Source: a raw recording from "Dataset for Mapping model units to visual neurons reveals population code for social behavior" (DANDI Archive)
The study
Lobula columnar (LC) neurons carry visual signals from the fruit fly's optic lobe to the central brain, where the axons of each type converge in one optic glomerulus. The authors combine silencing of LC types in courting males, a neural-network model and calcium imaging to ask how LC types encode the sight of a female and guide courtship.

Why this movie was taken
It is one of many recordings made to measure visual responses of five LC types (LC6, LC11, LC12, LC15, LC17); the file does not say which type this is. A head-fixed male, 4-7 days old, on an air-supported ball faced a screen on his right showing moving spots or an animated female; stimulus times are not recorded. Single-plane two-photon imaging of GCaMP6f (brighter when calcium rises) in LC axon terminals, right hemisphere. Left: fluorescence. Right: smoothed rise above each pixel's 25th percentile in this clip. 200 frames, 0.3 s apart (15 raw frames averaged), 0-59.7 s of an excerpt from a longer session. Sideways motion corrected; depth motion and bleaching not. Speckle is photon noise. Scale unknown; the picture may be rotated or mirrored.

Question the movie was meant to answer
Does calcium in this glomerulus change during the visual session, and if so when, where and by how much?

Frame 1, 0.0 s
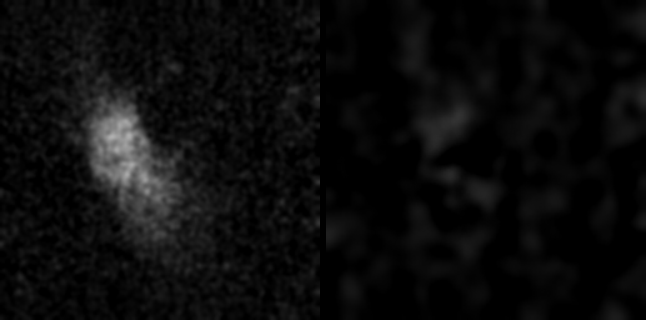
The bundled axon terminals of one LC type fill this optic glomerulus, a compact elongated neuropil with a denser, brighter lobe tapering into a dimmer one. Each LC neuron gathers input through dendrites over a small patch of the lobula, so the population tiles visual space. In the glomerulus their axons intermingle, and in most types studied the retinal map is largely lost, so downstream neurons read something closer to a pooled signal. When a suitable object crosses the receptive fields, depolarization spreads down the axons, voltage-gated calcium channels open in the terminals, and the calcium that drives transmitter release also binds GCaMP6f. The sensor rises within a few hundred milliseconds and decays more slowly, so it reports summed presynaptic activity rather than single spikes.

The experiment asks whether moving spots or a female-like image recruit these terminals in the courting sex, and how strongly.

At this moment the terminals appear to be near rest. GCaMP6f outlines the glomerulus, but that brightness mixes expression level, terminal density and resting calcium. The rise above baseline is only faint and patchy, and similar patches lie outside the glomerulus, so most are probably photon noise. A weak residual response in the denser lobe cannot be excluded.

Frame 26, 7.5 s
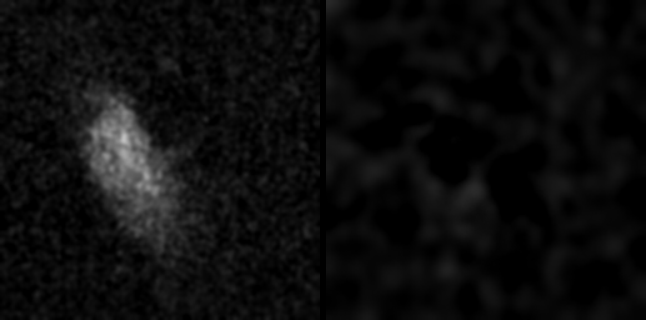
The LC terminals stay close to their resting calcium level through these 7.5 s, with no glomerulus-wide rise. Faint patches, including a compact one in the denser lobe at 2.4 s, change place from one sampled moment to the next and are about as weak as those outside the neuropil. A shared visual drive would instead be expected to lift many intermingled terminals together and fade smoothly with GCaMP6f's decay. By 7.5 s most of the glomerulus shows almost no rise above baseline, and its mean signal has stayed within about 6% of rest throughout.

Quiet terminals suggest that few of these neurons are being driven strongly, perhaps because the screen is blank or its object is a poor match for this type's tuning. Adaptation or inhibition could also keep them quiet, and without stimulus times these cannot be separated. Weak firing in a few axons could also be lost in the noise.

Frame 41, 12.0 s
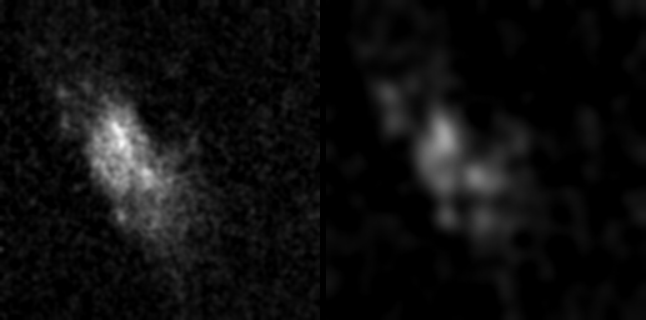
The LC terminals have now been recruited: after staying near rest through 11.7 s, with only flicker and a weak patch in the denser lobe, GCaMP6f rises by about 25% over the whole glomerulus within one 0.3 s step. The speed fits a burst of depolarization opening calcium channels in many terminals at once, probably because an object on the screen has begun driving their dendrites in the lobula, though self-motion or internal state could also contribute.

The rise is patchy but shared. The brightest focus lies in the denser lobe, with separate foci toward the tapering lobe, yet relative to its own baseline the tapering lobe gains about as much (roughly 30%, against 23%). Some axons or clusters of boutons therefore carry more calcium than their neighbours within a population that is broadly driven. Because the retinal map is largely lost in most types, these foci need not mark positions in visual space. Small spots also light up just beyond the denser end, perhaps axons entering the glomerulus. No part of the neuropil dims, as a plane sliding to another depth should make some parts do, so calcium is the likelier source; how the signal decays will help to test this.

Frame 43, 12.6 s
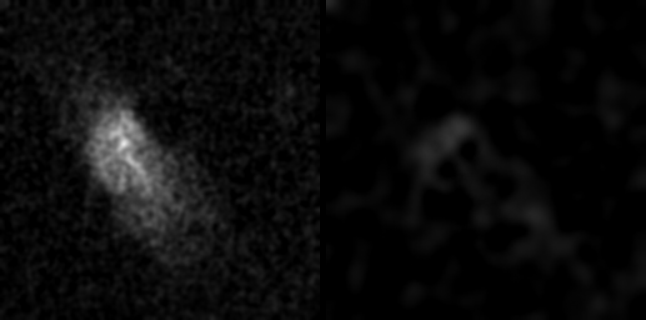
The LC terminals return almost to resting level within 0.6 s, so whatever drove them at 12.0 s was brief. The whole-glomerulus rise falls from about 25% to 14% at 12.3 s and 4% at 12.6 s. At 12.3 s the strongest foci, one in the denser lobe and one beside it, are weaker but still in place; by 12.6 s only a faint band remains in the denser lobe. Fading in the same boutons is what calcium clearance should produce: the drive ended, channels closed, pumps and buffers cleared the calcium, and GCaMP6f released it. That decay is fast but plausible for this sensor after a short burst.

The spots beyond the denser end fade sooner than the main foci, perhaps because calcium clears faster in thin entering axons, although they were also weaker to begin with. The fine texture of the glomerulus stays as steady as at rest and no part of it dims, so a small, short calcium transient is better supported than a depth shift, which a single plane cannot fully exclude. A sustained response to a visual object is not supported here.

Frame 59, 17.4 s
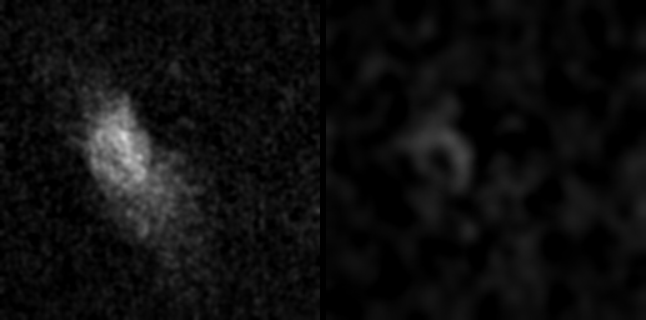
The LC terminals stay near resting calcium through most of these 4.8 s, so the brief signal at 12.0 s is not followed by sustained or repeated activity. Weak patches wander from the denser lobe at 14.1 s to the tapering lobe at 15.9 s and back, as expected of noise or scattered weak firing rather than of a drive shared by many intermingled axons.

At 17.4 s a faint arc curves through the denser lobe, slightly stronger than the preceding patches and far from filling the glomerulus. The mean signal is also up by about 7%, with 8% in the denser lobe and 4% in the tapering lobe, which exceeds the usual fluctuation. A few axons may therefore be starting to load calcium. The lobe's shape and texture barely depart from their usual scatter, so a depth shift is not needed to explain this small rise. A true onset should build in the same terminals and then decay smoothly, and one sample cannot show that.

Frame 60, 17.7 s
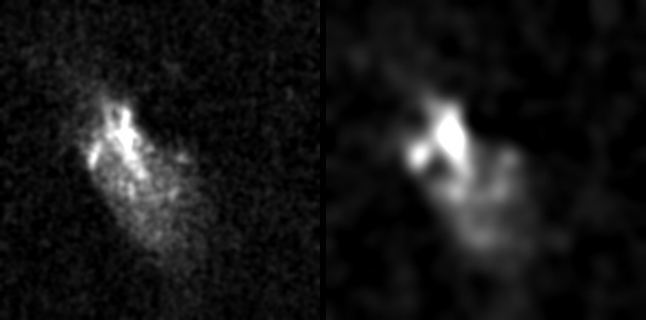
The LC terminals are now strongly recruited: GCaMP6f rises by at least half over the whole glomerulus within a single 0.3 s step. It can brighten this fast when a burst of spikes opens calcium channels in many boutons, and a visual object exciting part of the population would be a natural cause. The brightest signal sits in a forked strand through the denser lobe and a separate spot on its margin. Strands this thin look like individual axons or small bundles carrying more calcium than their neighbours. The recruitment is nonetheless shared, because the tapering lobe gains about 60% over its own baseline, as much in proportion as the denser lobe.

Tissue between strand and spot rises by roughly a third too, and no part of the glomerulus dims, so its ragged outline can come from bright boutons standing out over the resting neuropil. The foci do not match those at 12.0 s, so a different set of axons may have led this time, or the plane may have shifted somewhat between the two. Calcium is the better explanation, and the faint arc at 17.4 s was probably its onset.

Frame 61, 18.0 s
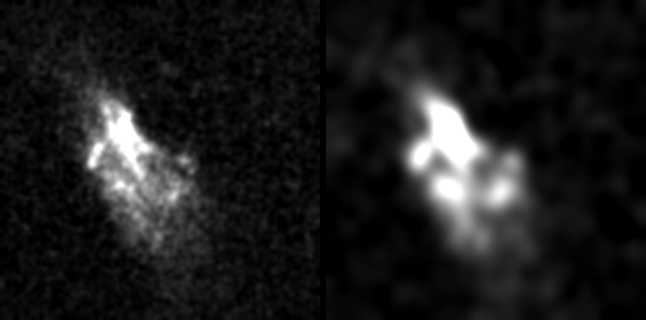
The LC terminals are still gaining calcium signal, and the rise now reaches almost the whole glomerulus, at least 80% above rest on average. The strand in the denser lobe and the spot on its margin brighten further in the same places, and two patches toward the tapering lobe become strong foci. A second step of growth in the same structures is what continued firing should produce: channels keep opening in the boutons, calcium enters faster than it is cleared, and GCaMP6f, slower than the spikes, adds up the bursts. A sustained visual drive of a few hundred milliseconds is a plausible cause, though unproven without stimulus times.

The tapering lobe takes full part: it is dimmer throughout, but relative to its own baseline it nearly doubles. The contrast between foci and surroundings therefore reflects denser or more active boutons on top of a population-wide rise, rather than a lobe left out. The brightest foci exceed the display range, so the true peak is higher. A smooth decay in these same foci would strengthen the calcium reading.

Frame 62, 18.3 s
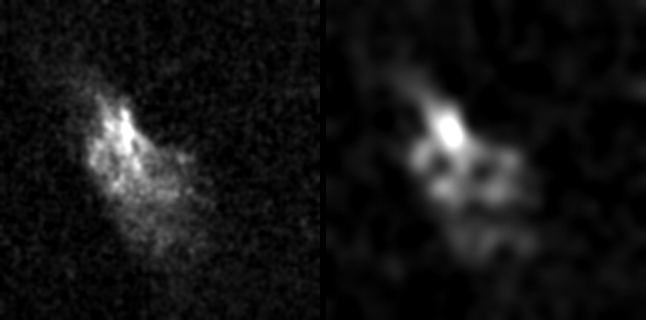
The LC terminals are now losing calcium signal, so the rise that began at 17.7 s peaked near 18.0 s. Averaged over the glomerulus it drops by almost half in 0.3 s, to about 44% above rest. The broad strand in the denser lobe shrinks to a core that is still strongly raised, and the spot on its margin and the two foci toward the tapering lobe fade in place. Fading in the same structures is what calcium clearance predicts: as firing slackens, channels close, pumps and buffers lower calcium, and GCaMP6f releases it. This strengthens the calcium reading, and the continued firing I inferred at 18.0 s was probably short.

Both lobes fall together and keep similar proportional rises, as expected if the whole population shared the drive. The core stays highest, perhaps because those axons still fire or started with more calcium. The drop is quick but plausible for this sensor, and no part of the neuropil falls below rest, as parts of it should if the brain had simply moved in depth.

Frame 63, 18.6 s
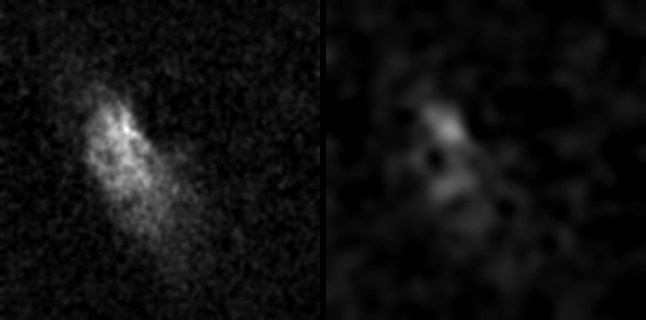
The LC terminals keep losing calcium signal and are now only about 18% above rest, less than half the level 0.3 s earlier. The denser-lobe core remains moderately raised, with a weaker band nearer the tapering lobe, while the spot on the margin and the foci on the opposite flank nearly vanish. Calcium clearance leaves such a residue where the signal was strongest, since pumps and buffers need time and GCaMP6f releases calcium slowly.

The ragged, branching look gives way to a compact ellipse because the bright boutons that made it are fading back into the resting neuropil. What remains is a weaker copy of the pattern at 18.3 s, and the underlying texture is back to its usual state. The fall is steep and similar in both lobes, which fits a short burst shared by many axons and then cleared, with little or no new firing. Faint structures outside the glomerulus are somewhat dimmer here, so slight brain movement may accompany the decay, but it is not needed to explain it.

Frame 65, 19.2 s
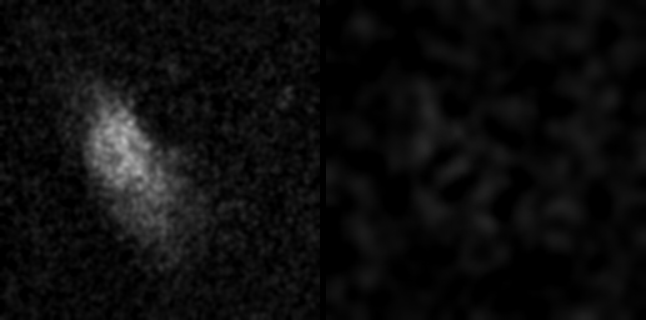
The LC terminals have returned to resting calcium, closing an episode of about 1.5 s. The denser-lobe core, still moderately raised at 18.6 s, falls to a faint trace in the same place by 18.9 s, when the whole glomerulus is only 4% above rest, and is lost in the noise by 19.2 s. The weaker band toward the tapering lobe is already gone at 18.9 s. From its peak the signal roughly halved in the first 0.3 s and fell faster in each of the next two steps, ending in a small remainder. This fits calcium being pumped out and GCaMP6f releasing the rest with no new spikes to refill it.

The glomerulus keeps its compact outline and usual texture as the residue fades, so calcium remains the likeliest source. Whatever drove these axons was probably brief, of the order of half a second; a passing object would fit. The fly's own movement is another possible influence, and nothing here separates them.

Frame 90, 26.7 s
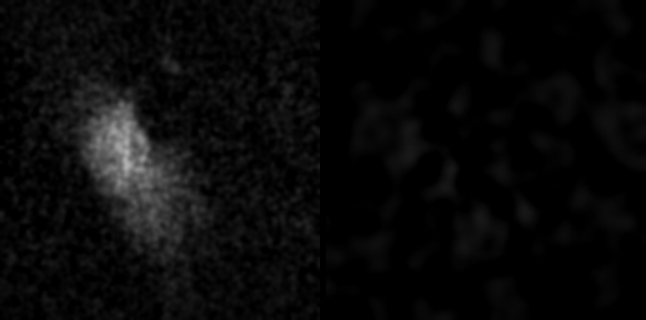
The LC terminals spend most of these 7.5 s near resting calcium, with one weak, brief exception. At 22.8 s a modest rise of about 8% runs along the glomerulus, slightly stronger in two small foci; half of it remains 0.3 s later and none by 23.4 s. Unlike the wandering patches, it follows the neuropil's long axis, and both lobes share it, so many terminals may have taken in a little calcium together, as after weak or short input. It is about a tenth of the 18.0 s peak. The faint haze outside the glomerulus also brightens a little then, but the rise remains after that is allowed for.

By 26.7 s almost no rise is left, and the haze has faded across the whole field, inside and outside the neuropil alike, so this last drop is not calcium leaving the terminals. The outline and contrast of the two lobes stay within their usual scatter. Weak input, an empty screen or a poorly matched object could all keep these neurons quiet.

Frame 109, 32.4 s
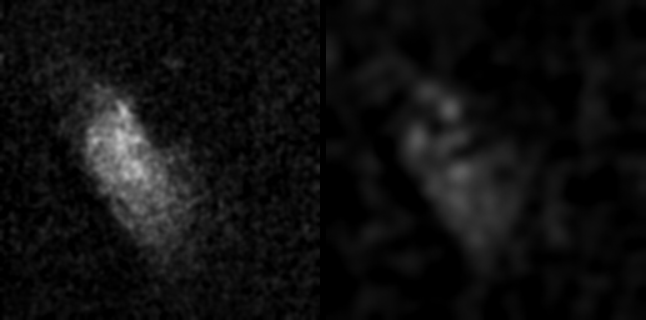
The LC terminals are now gaining calcium signal across much of the glomerulus, after staying near rest through 32.1 s. Until then the faint haze was as strong outside the neuropil as within it, and at 27.6 s the rise vanished across the whole field, so those fluctuations are probably not terminal calcium. Within one 0.3 s step the glomerulus rises by about 16%, filling the tapering lobe and breaking into several brighter foci in the denser lobe, while surrounding tissue stays dark.

Such a broad rise among intermingled axons is what a shared drive should produce. Relative to its own baseline the tapering lobe gains more (about 26%) than the denser lobe (15%), unlike the 17.7 s onset, when both gained nearly alike, so the mix of axons or boutons leading the response may differ. A visual object exciting many LC neurons is a plausible cause; self-motion is another. The glomerulus looks slightly larger, with a newly bright tip, as its dim margin brightens. No part falls below rest, so a depth shift is not required, although it could contribute. Whether the lobes decay smoothly will help to separate the two.

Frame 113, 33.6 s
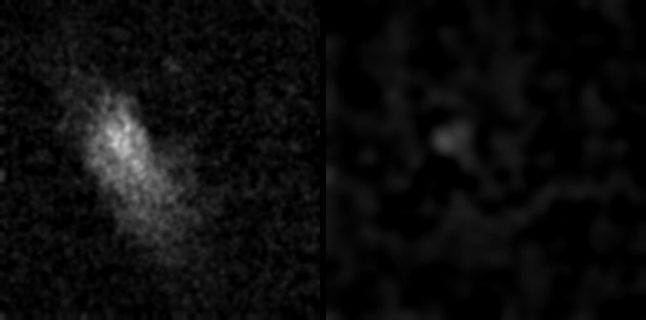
The LC terminals reach a brief peak and then fall almost to resting level, so this episode also lasts only about 1 s. The whole-glomerulus rise climbs to about 26% at 32.7 s, mainly along both flanks of the denser lobe. It is still 23% at 33.0 s, then drops to 9% by 33.3 s and 3% by 33.6 s. Short firing followed by calcium clearance would produce such a rise and fall, and a passing object or self-motion could supply the drive. The tapering lobe decays smoothly too, from about 30% to 27%, 19% and 5%, passing the test I set at 32.4 s.

The fine pattern is less constant than the total. The raised flanks at 32.7 s close into a ring by 33.0 s, and the centre of that ring looks slightly dim at 33.3 s, at the edge of the noise. Boutons firing at slightly different times could do this, as could a small movement that brings different boutons into the plane. The sites also differ from those of 12.0 and 18.0 s, so another mix of axons may be active. A shared calcium rise is well supported; its exact spatial pattern is less certain.

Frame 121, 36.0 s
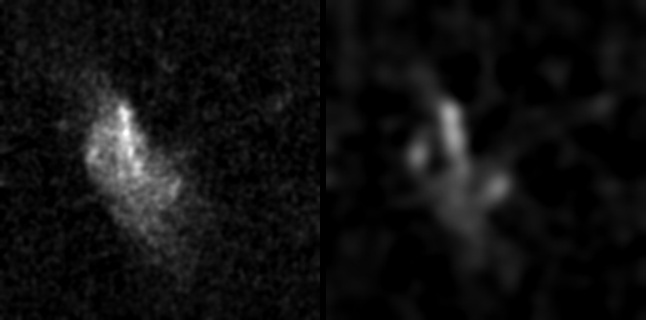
The LC terminals settle back to resting calcium by 33.9 s and stay there through 35.7 s, then gain a strong, patterned signal within one 0.3 s step, averaging 23% over the glomerulus. It is highest in a thin strand through the denser lobe, with separate foci on that lobe's margin and on the opposite flank, and a smoother rise of nearly 30% fills the tapering lobe. A burst opening calcium channels in many axons could brighten GCaMP6f this fast.

The layout closely matches that of 17.7–18.0 s, down to the strand and marginal spot. The same few axons may carry the most calcium whenever a similar stimulus or state drives the population. Tissue between strand and spot stays near rest rather than dimming, so bright boutons over a resting neuropil can account for the ragged outline. However, a faint structure well outside the glomerulus appears displaced from its usual place, so the brain probably moved a little around this time, perhaps as the fly moved. Calcium is the likelier main source, with some movement added.

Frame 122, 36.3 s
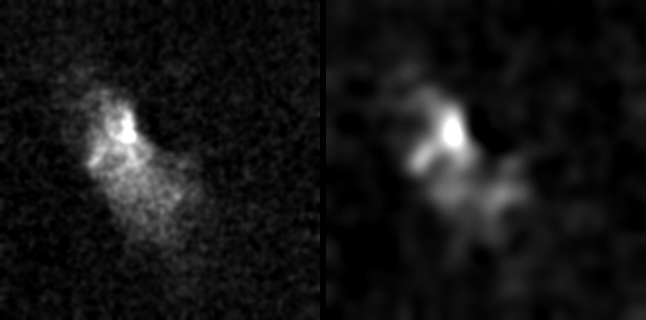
The LC terminals carry still more GCaMP6f signal than at 36.0 s, at least 42% above rest on average, with the strongest focus now in the denser lobe. The thin strand there gives way to a compact, much brighter core, and a band joins it to the lobe's margin. The tapering lobe also rises to about 42%, in patches. Continued firing would add calcium this way, as channels reopen before pumps have cleared the last burst, and GCaMP6f sums the entry. A visual object could supply that drive, perhaps together with self-motion.

The strand does not simply brighten in place: its outer end dims as the core intensifies, the marginal spot becomes a slanted band, and the focus on the opposite flank spreads. Faint structures outside the glomerulus are also weakest here, so the brain is probably still moving slightly, and some boutons may have shifted in or out of the plane. Yet both lobes gain alike and almost nothing falls below rest, so the shared rise is good evidence for recruitment, and the match with the 17.7–18.3 s layout persists. The exact shape of the core is less reliable.

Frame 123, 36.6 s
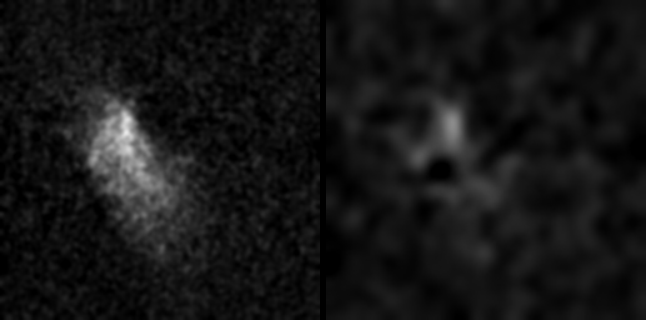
The LC terminals lose most of their raised GCaMP6f signal within 0.3 s, falling from at least 42% to about 13% above rest, so the peak seen at 36.3 s was brief. The denser-lobe core stays moderately raised in roughly the same place, the band toward the lobe's margin shrinks to a weak spot, and the tapering lobe keeps faint patches, about 15% above its own rest. If firing has stopped, calcium clearance would leave the longest trace where most had accumulated, as the core does. The two lobes again fall together.

The pattern left is a fainter copy of the one at 36.3 s, which favours decay in the same boutons over a change of depth. A small round area just below the core looks dimmer than rest, but only at the edge of what noise produces. The slim, even ellipse reappears because the bright boutons no longer stand out over the resting neuropil. A faint structure outside the glomerulus is still displaced and weak, so slight brain movement continues and could steepen the fall. The fate of the core is the next test.

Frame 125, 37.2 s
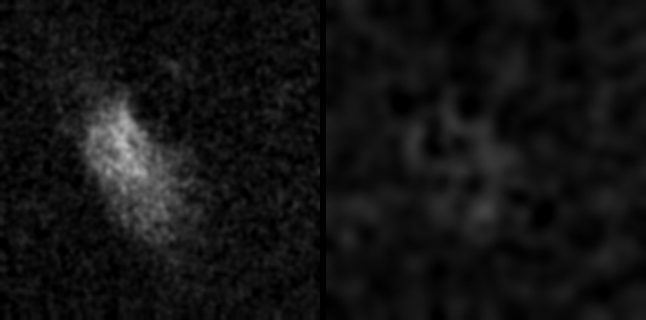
The LC terminals return almost to resting calcium, closing an episode that lasted little more than 1 s. The denser-lobe core, still moderately raised at 36.6 s, shrinks by 36.9 s to a weak patch in the same place, and by 37.2 s only faint arcs remain. The whole glomerulus is then about 5% above rest, a small remainder shared by both lobes. The glomerulus keeps nearly the same slim outline through most of this decline, so the core passes the test I set at 36.6 s. Pumps and buffers clearing the last calcium, with no new spikes to refill it, would give this short tail.

The same sequence ended the 17.7 s episode: a steep loss, then a small remainder fading in place. Brief firing in a similar set of axons could explain both. The denser lobe looks slightly broader by 37.2 s, so a little brain settling may contribute to the tail, and the fly's own movement is a plausible link. Haze outside the neuropil is also raised at this time and is not terminal calcium.

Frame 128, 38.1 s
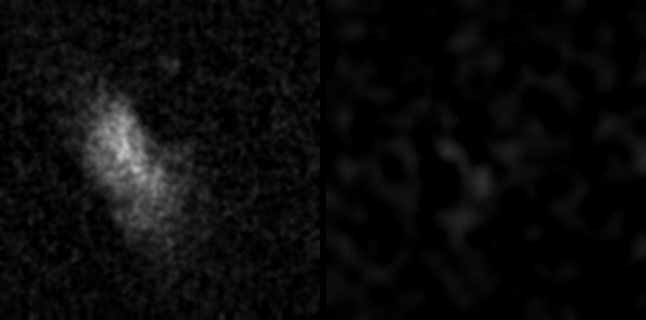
The LC terminals remain at resting calcium through this 0.9 s, so the episode that closed by 37.2 s is not followed by renewed firing strong enough to detect. Weak patches appear in the denser lobe at 37.5 s, lie mostly toward the tapering lobe at 37.8 s, and give way by 38.1 s to a faint beaded strand running from the denser lobe toward the tapering one. None persists or grows in place, as calcium loading in the same boutons should, so most are probably noise or scattered weak activity.

At 38.1 s the faint haze falls across the whole field, including tissue outside the glomerulus, much as at 27.6 s, so this drop is probably not calcium leaving the terminals. The strand stands out partly because its surroundings are darker. It coincides with a slightly brighter streak in the neuropil, so a few axons might be starting to load calcium, or a small depth shift may have brought them into the plane.

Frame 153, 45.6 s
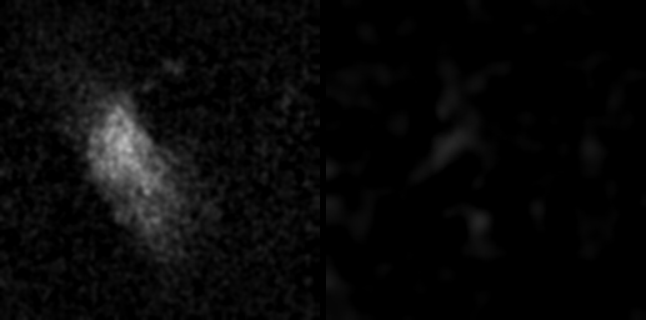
The LC terminals stay near resting calcium for most of these 7.5 s, with only weak, brief rises late in the interval. The beaded strand at 38.1 s does not grow in place, so it was probably not the start of an episode. At 39.3 s the haze is as strong outside the neuropil as within it, and by 42.0 s almost nothing is raised.

At 42.9 s a faint rise of about 8% runs along both lobes for a single sample, while tissue outside stays dark. It is near the limit of detection and resembles the weak rise at 22.8 s, so a little calcium may have entered many terminals together after short or weak input. A faint focus is left in the denser lobe at 43.2 s. At 44.4 s a modestly raised patch appears there, and by 45.6 s only a faint slanted band remains nearby. A few axons may have fired briefly and then cleared their calcium, but none of this approaches the earlier episodes. The shape of the denser lobe stays within its usual scatter, so depth movement need not be invoked.

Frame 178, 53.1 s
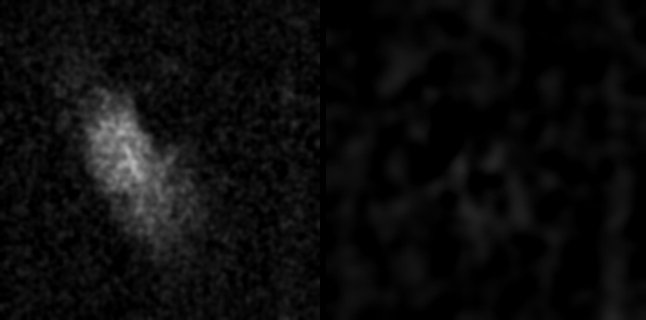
The LC terminals stay near resting calcium for most of these 7.5 s, extending the quiet since 37.2 s to about 16 s, broken by one small, single-sample rise. The slanted band at 45.6 s gives way to a slightly stronger patch in the denser lobe at 46.8 s, which has gone by 48.0 s. At 48.6 s a thin strand through the denser lobe then lights up, lifting the glomerulus by about 10% and largely gone 0.3 s later. It lies along nearly the same course as the strand at 36.0 s, so the same axons may have fired briefly, now with little company: the tapering lobe gains only about 6%. Another weak patch appears in the denser lobe at 50.7 s and is lost by 51.9 s.

The glomerulus keeps about the same brightness, so loss of sensor is unlikely to explain the quiet; weak or absent drive is more likely. At 53.1 s faint strands reach toward the tapering lobe, one coinciding with a thin bright streak in the neuropil. A similar strand at 38.1 s led to nothing, so this is not yet evidence of recruitment.

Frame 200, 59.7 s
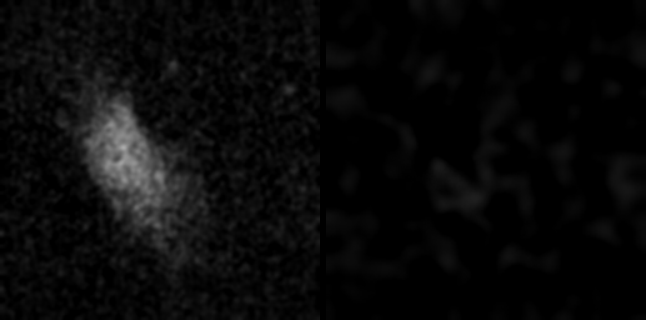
The LC terminals end the excerpt near resting calcium, about 22 s after the last strong episode. The strands at 53.1 s are gone by 54.3 s. From 55.5 to 59.4 s the tapering lobe sits about 6–13% above its baseline, reaching 22% at 57.0 s, while the denser lobe as a whole does not change and a small part of it dims. Such opposite changes, lasting seconds, suggest a small drift in depth more than shared calcium, although the short peak at 57.0 s could include weak firing. At 58.5 s the haze also covers tissue outside the glomerulus, so that part is not terminal calcium. The neuropil stays visible at similar brightness, so the sensor could still have reported a strong rise.

Over the minute, the glomerulus showed four brief signals, peaking near 12, 18, 33 and 36 s at about 25%, at least 80%, 26% and at least 42% above rest. They rose within 0.3–0.6 s, involved both lobes and fell together, with almost no dimming anywhere, so calcium is the likeliest source; some movement is likely near 36 s. A passing object could have driven them. Walking is known mainly to weaken small-object responses in LC11, LC12 and LC15 (PMC9651947), so it is a less obvious cause; stimulus times and walking records would decide.

